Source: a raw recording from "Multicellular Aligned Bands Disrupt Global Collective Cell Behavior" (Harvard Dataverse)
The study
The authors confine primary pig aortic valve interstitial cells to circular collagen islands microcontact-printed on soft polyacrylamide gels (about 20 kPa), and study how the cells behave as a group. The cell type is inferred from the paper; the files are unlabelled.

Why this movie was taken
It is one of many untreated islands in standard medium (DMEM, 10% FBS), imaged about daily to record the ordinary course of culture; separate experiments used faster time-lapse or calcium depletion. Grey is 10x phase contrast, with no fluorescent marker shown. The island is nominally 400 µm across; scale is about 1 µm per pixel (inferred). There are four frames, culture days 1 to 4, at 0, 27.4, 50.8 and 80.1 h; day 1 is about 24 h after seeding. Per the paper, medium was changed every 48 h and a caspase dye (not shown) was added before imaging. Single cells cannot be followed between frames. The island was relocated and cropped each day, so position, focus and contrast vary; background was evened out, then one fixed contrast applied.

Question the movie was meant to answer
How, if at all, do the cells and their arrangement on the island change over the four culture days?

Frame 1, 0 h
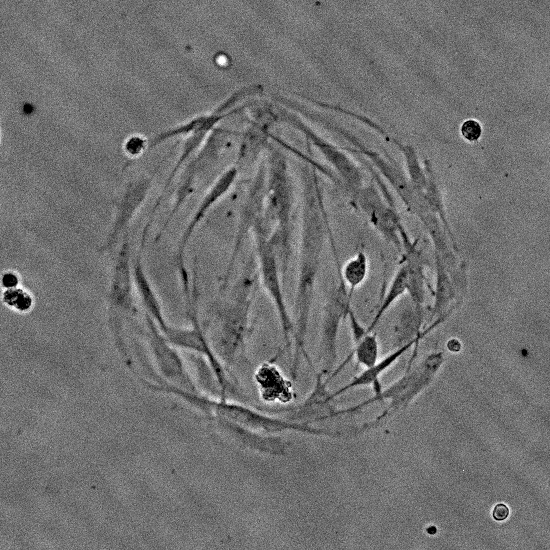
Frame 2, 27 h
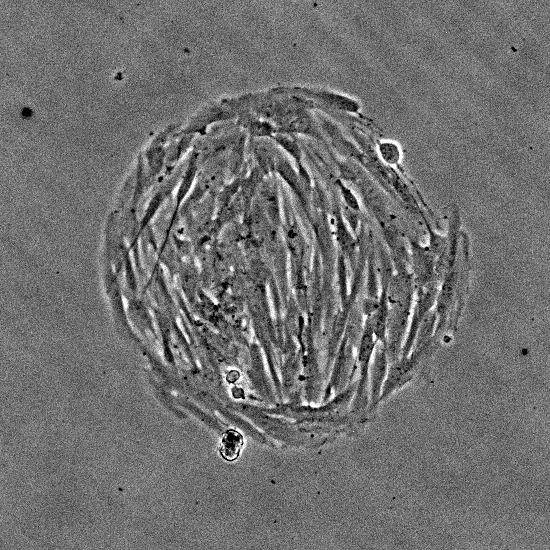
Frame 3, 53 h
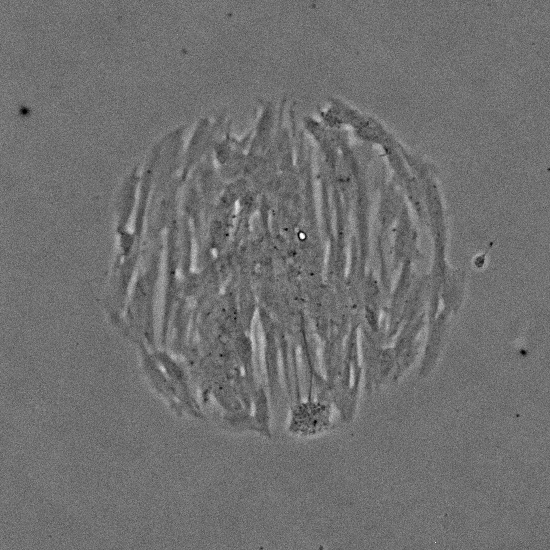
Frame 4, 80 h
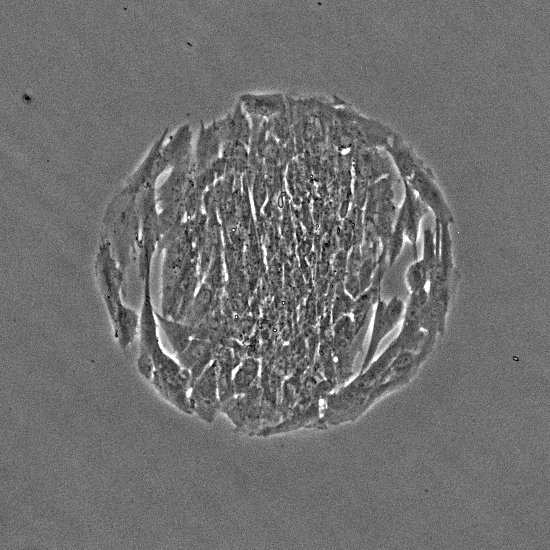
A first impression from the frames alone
Near mirror-image seams open on both flanks, as if core and rim band had become separate mechanical units. Seen: at 80 h several elongated gaps line up along each flank at a similar inset from the border. The rim band outside them still holds the edge, and the core stays joined to it at both poles. Inference: random cell loss should scatter gaps, whereas a matched pair of seams suggests tearing between cell sides where an inward-pulling core meets a rim band anchored on collagen. It is known that elongated contractile cells pull mainly along their length, so their side-to-side cohesion may be the weaker link. This is one island at one time point, and the notes report sister islands failing elsewhere.

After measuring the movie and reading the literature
Gaps open beside the band of aligned cells
On day 4, one of four round patches of heart-valve cells had its main gaps on both sides, between its middle band of aligned cells and its rim; the sides match only roughly, the other three opened elsewhere, and the cause was not tested.

What could not be tested comes first. No force, recoil, junction or death signal is shown, and nothing was imaged between 50.8 and 80.1 h, so the proposed mechanical separation of core and rim is untested. The tests that could be run narrow the observation.

Seen: by day 4 this island of valve cells has a vertical band of aligned cells and a border of cells along the edge, with long gaps between them on both sides. The three largest are 200, 159 and 113 px long, and flank gap area is similar left and right. Two of seven probed places match bare gel in level and noise; the other five do not clearly do so, and may be halo or thin cell sheet. Softening frame 4 to frame 3's contrast leaves the seams visible, while frame 3 shows little at that footprint, so they probably appeared after 50.8 h.

'Mirror-image' and 'not the poles' go too far. A top-bottom reflection fits as well as left-right (Dice 0.54, 0.55). Nine of 13 gaps are on the flanks (p = 0.13); area-weighted tests range from 0.03 to 0.14, all post hoc. There are notches near both poles, and cells bridge the seams.

Paired flank seams were the main openings in 1 of 4 islands. Island 28-1 has flank slits too, but its largest openings lie 5-6 degrees from the cell axis, at the band ends. Islands 4-2 and 3-2 have core/rim gaps 25, 23 and 9 degrees from it. Of 14 hand-read openings in these three, only 5 lie over 45 degrees off axis, and some may be flat cells. This speaks against side-to-side weakness as the general rule. It neither shows nor excludes core/rim separation.

The favoured explanation, about 50%, is contraction of a maturing aligned sheet that opens slits between cells. A vertical band runs parallel to a round border at its sides, so such slits must look tangential and two-sided there: the seams lie within 9-19 degrees of the cell axis and 10-24 of the rim tangent. Cell loss, or inward movement without tearing, remains possible.

The aligned band is the source paper's title result; the paper could not be opened. Nearest opened work is contractile hole formation in smooth muscle sheets. What is left as new is only the placement on both flanks, in one island. A time-lapse from 50 to 80 h with a death dye and traction would decide it.

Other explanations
Shares overlap; they are not exclusive.
1. Core and rim as separate mechanical units (first reader). About 15%. For: outline full at day 4 (solidity 0.978) with gaps inside; some core/rim gap in 4 of 4 islands by eye. Against: bridging cells, no continuous rim band seen at the poles in frame 3. Needed test, traction or recoil, cannot be run here.
2. Weak side-to-side cohesion decides where islands open. About 20%. For: direction of seams here; three slits in 28-1 are 68-79 degrees off axis. Against: the largest openings of 28-1 are 5-6 degrees from the axis; core/rim gaps in 4-2 and 3-2 lie 25, 23 and 9 degrees from it.
3. Cell death or detachment. About 20%. For: a caspase dye was in use, so death was expected. Against: no rounded bodies in the large gaps. The dye is not shown, so the needed test cannot be run.
4. Cells thinned or moved inward without tearing. About 20%. For: several probes are brighter than bare gel, and the flanks were sparse at 0 h. Against: frame 3 flanks look mostly covered, though soft.
5. Focus, contrast or background correction. Under 5% for the two bare-level voids; plausible for bright thin strips.

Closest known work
Nearest opened: PMC10008632 (passages), smooth muscle sheets in which contractile forces open a hole, modelled as brittle fracture then dewetting. Same: contractile elongated cells tearing their own sheet. Differs: the passages read do not describe round islands or paired seams at a rim. Left as new: only the place, on both flanks of a band, in one island.
PMC8478414 (opened, passages): confined fibroblast islands with mechanically different inner and boundary cells; the layer condenses on soft substrates. Differs: radial edge alignment and whole-layer retraction, not internal slits.
PMC13469578 (opened, passages): model of hole formation from defects in cell alignment; epithelial. It cites Sonam et al., PMC7614076, not available.
PMC11059169 (opened, passages): stress need not follow cell shape in epithelial layers, a caution against reading force from cell axis.
PMC10334361 (source): could not be opened.

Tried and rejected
- Brightness masks over all movies gave 39-55% 'gap' in earlier frames of this island and failed on the bright day-4 backgrounds of 4-2 and 3-2; not used to compare islands or days.
- Strict bare-gel mask: misses the obvious notch in 28-1, where the corrected level is 59 against 77, and fires on flat cells in soft frames; its negatives do not count.
- Special left-right mirror: rejected by the reflection test.
- Blur test: seams would survive frame 3's softness, but gap-area comparison between days was uninformative.
- Processing: background division and fixed contrast shift the level of bare areas and halos brighten narrow slits, so gap widths and bare status are uncertain; the two wide voids are unlikely to be created by it. No averaging or projection is recorded. Daily cropping and relocation limit alignment between days. Frame 3 is labelled 53 h in one place and 50.8 h in the metadata.

